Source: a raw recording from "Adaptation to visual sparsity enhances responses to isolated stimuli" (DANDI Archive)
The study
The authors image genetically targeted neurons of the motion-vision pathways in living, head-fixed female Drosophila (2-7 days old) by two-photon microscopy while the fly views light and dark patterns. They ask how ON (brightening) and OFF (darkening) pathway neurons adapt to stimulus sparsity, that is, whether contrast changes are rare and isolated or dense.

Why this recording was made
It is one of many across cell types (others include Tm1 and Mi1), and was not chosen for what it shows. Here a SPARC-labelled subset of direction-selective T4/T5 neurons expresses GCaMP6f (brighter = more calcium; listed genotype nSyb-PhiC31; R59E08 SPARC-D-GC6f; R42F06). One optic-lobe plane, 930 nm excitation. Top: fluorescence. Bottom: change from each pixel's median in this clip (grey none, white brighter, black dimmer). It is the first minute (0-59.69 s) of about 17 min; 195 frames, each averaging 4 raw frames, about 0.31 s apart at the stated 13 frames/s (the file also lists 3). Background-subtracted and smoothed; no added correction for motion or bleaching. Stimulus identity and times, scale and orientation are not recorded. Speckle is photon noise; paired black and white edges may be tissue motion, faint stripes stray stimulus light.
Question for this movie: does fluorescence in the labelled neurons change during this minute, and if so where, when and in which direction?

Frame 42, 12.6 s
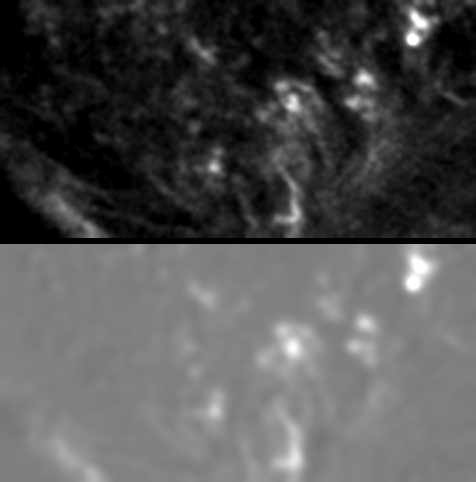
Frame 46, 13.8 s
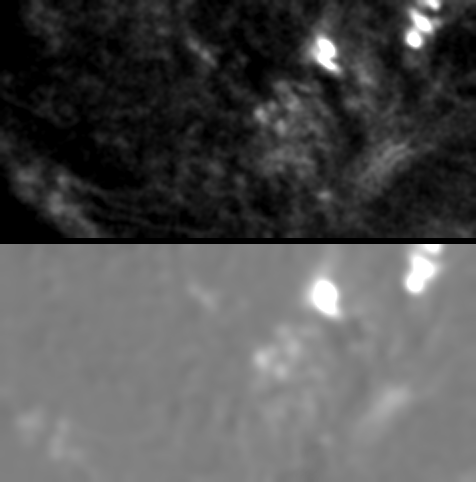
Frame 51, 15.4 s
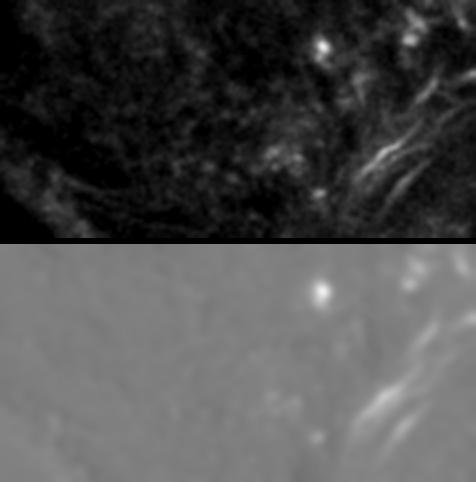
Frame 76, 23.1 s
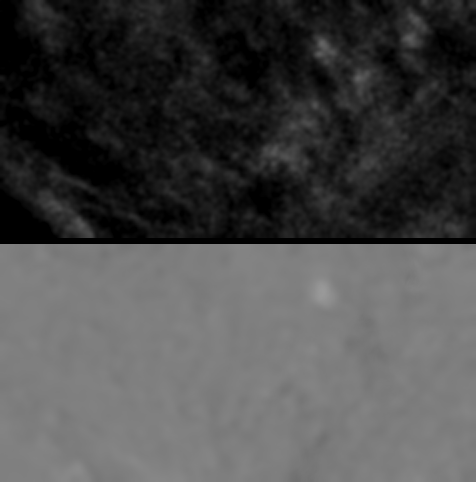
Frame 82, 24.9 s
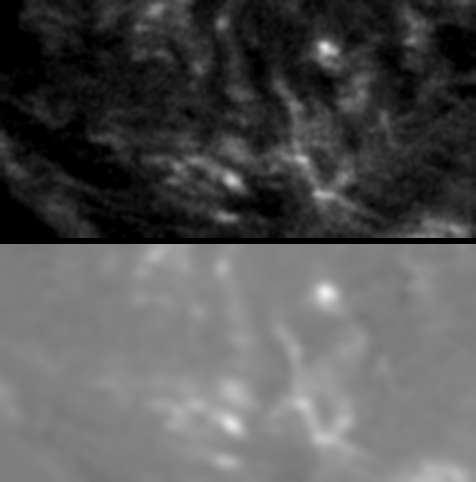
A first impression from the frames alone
Two sets of labelled structures alternate from bout to bout, while sweep direction changes only after every second bout. Seen: the bouts near 10-13, 33-36 and 58-59 s share structures: pocket boutons at 10.2, 33.8 and 59.7 s, and a bent neurite beside the pocket with the pair beyond the cleft at 12.6 and 34.5 s. The bouts near 24-26 and 46-48 s share a different set: branching processes beyond the pocket, a field-corner patch, and a thin neurite with a swollen tip that looks nearly the same at 25.5 and 47.7 s. Set A is mostly bouton-like and set B more neurite-like. Direction follows another rule: toward the pocket and cleft near 12 and 24 s, away from them near 34 and 46 s. The four complete sweeps therefore look like a two-by-two pattern of set and direction. The notes report the reversal but not the alternation of sets. Inference: contrast polarity (T4 against T5) or a second stimulus feature could select the set while motion direction sets the order. A stimulus-locked change of depth that exposes other arbors is the main alternative.

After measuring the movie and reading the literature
Alternating neurite groups, one reversal of sweep direction
In one fly's motion-vision neurons, four complete waves of activity tend to alternate between two overlapping groups of labelled structures and reverse direction once, midway, as would be expected if light and dark edges took turns moving one way and then back, although no stimulus log is available to prove it.

T4 neurons report moving brightening edges and T5 moving darkening edges, each in four direction-tuned subtypes (established knowledge). A wide moving edge should therefore send a wave of calcium across labelled processes, with polarity and direction choosing which take part.

What cannot be shown comes first. There is no stimulus log, static marker or later minute, so cause is untested. The clip holds four complete bouts and one reversal; a fifth bout begins but its direction is unresolved (rho 0.23, p=0.22). 'Only after every second bout' is thus an extrapolation.

What is seen: activity peaks near 13, 25, 34.5 and 47 s. All four bouts cross the field along the same axis, two rightward and then two leftward (peak time against x +0.82, +0.78, -0.78, -0.79), although the first part of bout 1 has no such order. Structures follow another rule. Bouts 1 and 3 share a map (r 0.46, null limit 0.16), and the sharing survives resampling by region (excess 0.51, CI 0.29-0.74). Bout 5 joins them (0.45 and 0.44, against -0.01 and -0.25). Bouts 2 and 4 share less: 0.27 in pixels, scarcely above displaced maps, and no secure excess across structures (0.08, CI -0.26 to 0.46). The field-corner patch and the branching neurite mark them clearly. Of 67 structures, 26 favour set A, 26 set B and 15 neither. Shared structures reverse their order within each set (-0.53, -0.58), but cross-set order agrees with prediction in only some pairs, and frame matching gave a wrong order for bouts 1 and 2.

Depth change is the main artefact. Pixels that never become active do not group by set, but image shifts reach 2-3 half-size pixels in the second and fourth bouts, so a small contribution remains possible. Averaging and smoothing cannot generate seconds-long sweeps, though they raise map overlap.

One of four other movies gives partial support: in another T4/T5 fly one column responds at 25.5 and 46.8 s but scarcely at the set A times (p=0.03, chosen after looking). Set A does not repeat there (0.16).

The likeliest cause is alternating light and dark edges with direction reversed after a pair (0.7, inference). Published work uses such edges and sorts T4/T5 pixels by contrast and direction. Direction selectivity here, median 0.54 and 0.61, is below the published 0.8; mixed processes may explain this. I judge the result ordinary.

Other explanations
1. Another alternating stimulus feature (speed, contrast, edge against bar): about 0.15; same pattern expected, needs the log.

2. Direction-selective subtypes without a second feature: about 0.05. A-bout sharing across directions argues against it; weak B1-B2 sharing and 24 of 67 one-bout structures argue for part of it.

3. Stimulus-locked depth change: about 0.06. Shifts reach 2-3 half-size pixels, in the B bouts. Never-active pixels do not group by set (A1-A2 0.88-0.90, B1-B2 0.78-0.83, cross-set 0.76-0.92), and structures light in order. But B2 and A3 match the rest least, so a small change in B2 is not excluded; no static marker exists.

4. Chance grouping of four bouts: about 0.04. Set A survives cluster bootstrap; set B alone does not.

5. Bleaching or saturation: rejected; quiet means 0.053-0.056, at most 0.6% of top-panel pixels saturated.

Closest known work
Nearest: PMC8769539 (passages opened). Same: ON and OFF edges; T4/T5 pixels sorted by contrast preference, direction preference and response time, the same factors inferred here. Differs: known stimuli in pseudorandom order, many terminals.

PMC13211874 (passages opened): sessions start with ON and OFF edges in four directions to find terminals. Differs: 20 deg/s, pseudorandom, another laboratory.

PMC5582866 (passages opened): direction selectivity about 0.8 per layer, also for ON and OFF edges; lower here.

PMC10522332 (passages opened): regions called T4- or T5-dominant by light against dark edges; sequence not given.

Left as new: nothing established; only this raw bout sequence in sparsely labelled cells.

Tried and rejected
Depth alternation: no set-wise grouping. Polarity from Mi1 and Tm1 clock times: failed; bouts fall at other times. Direction of the fifth bout: unresolved. Frame-order matching as proof of reversal: rejected, wrong for A1/B1. Set B as an independent structure-level result: not supported. Lasting tonic state by set: weak.

Processing: averaging four frames (0.31 s) cannot make or reverse sweeps lasting 1.5-4.7 s (10-90% spread), but blurs order between near neighbours. Maximum projection ignores time and adds overlap when different processes share a pixel. Difference from the clip median cannot create alternation between bouts by itself, but subtracts a baseline that favours no bout. Smoothing inflates neighbour correlation, hence the displaced-map and cluster tests. The one-minute excerpt is why only one reversal is available.

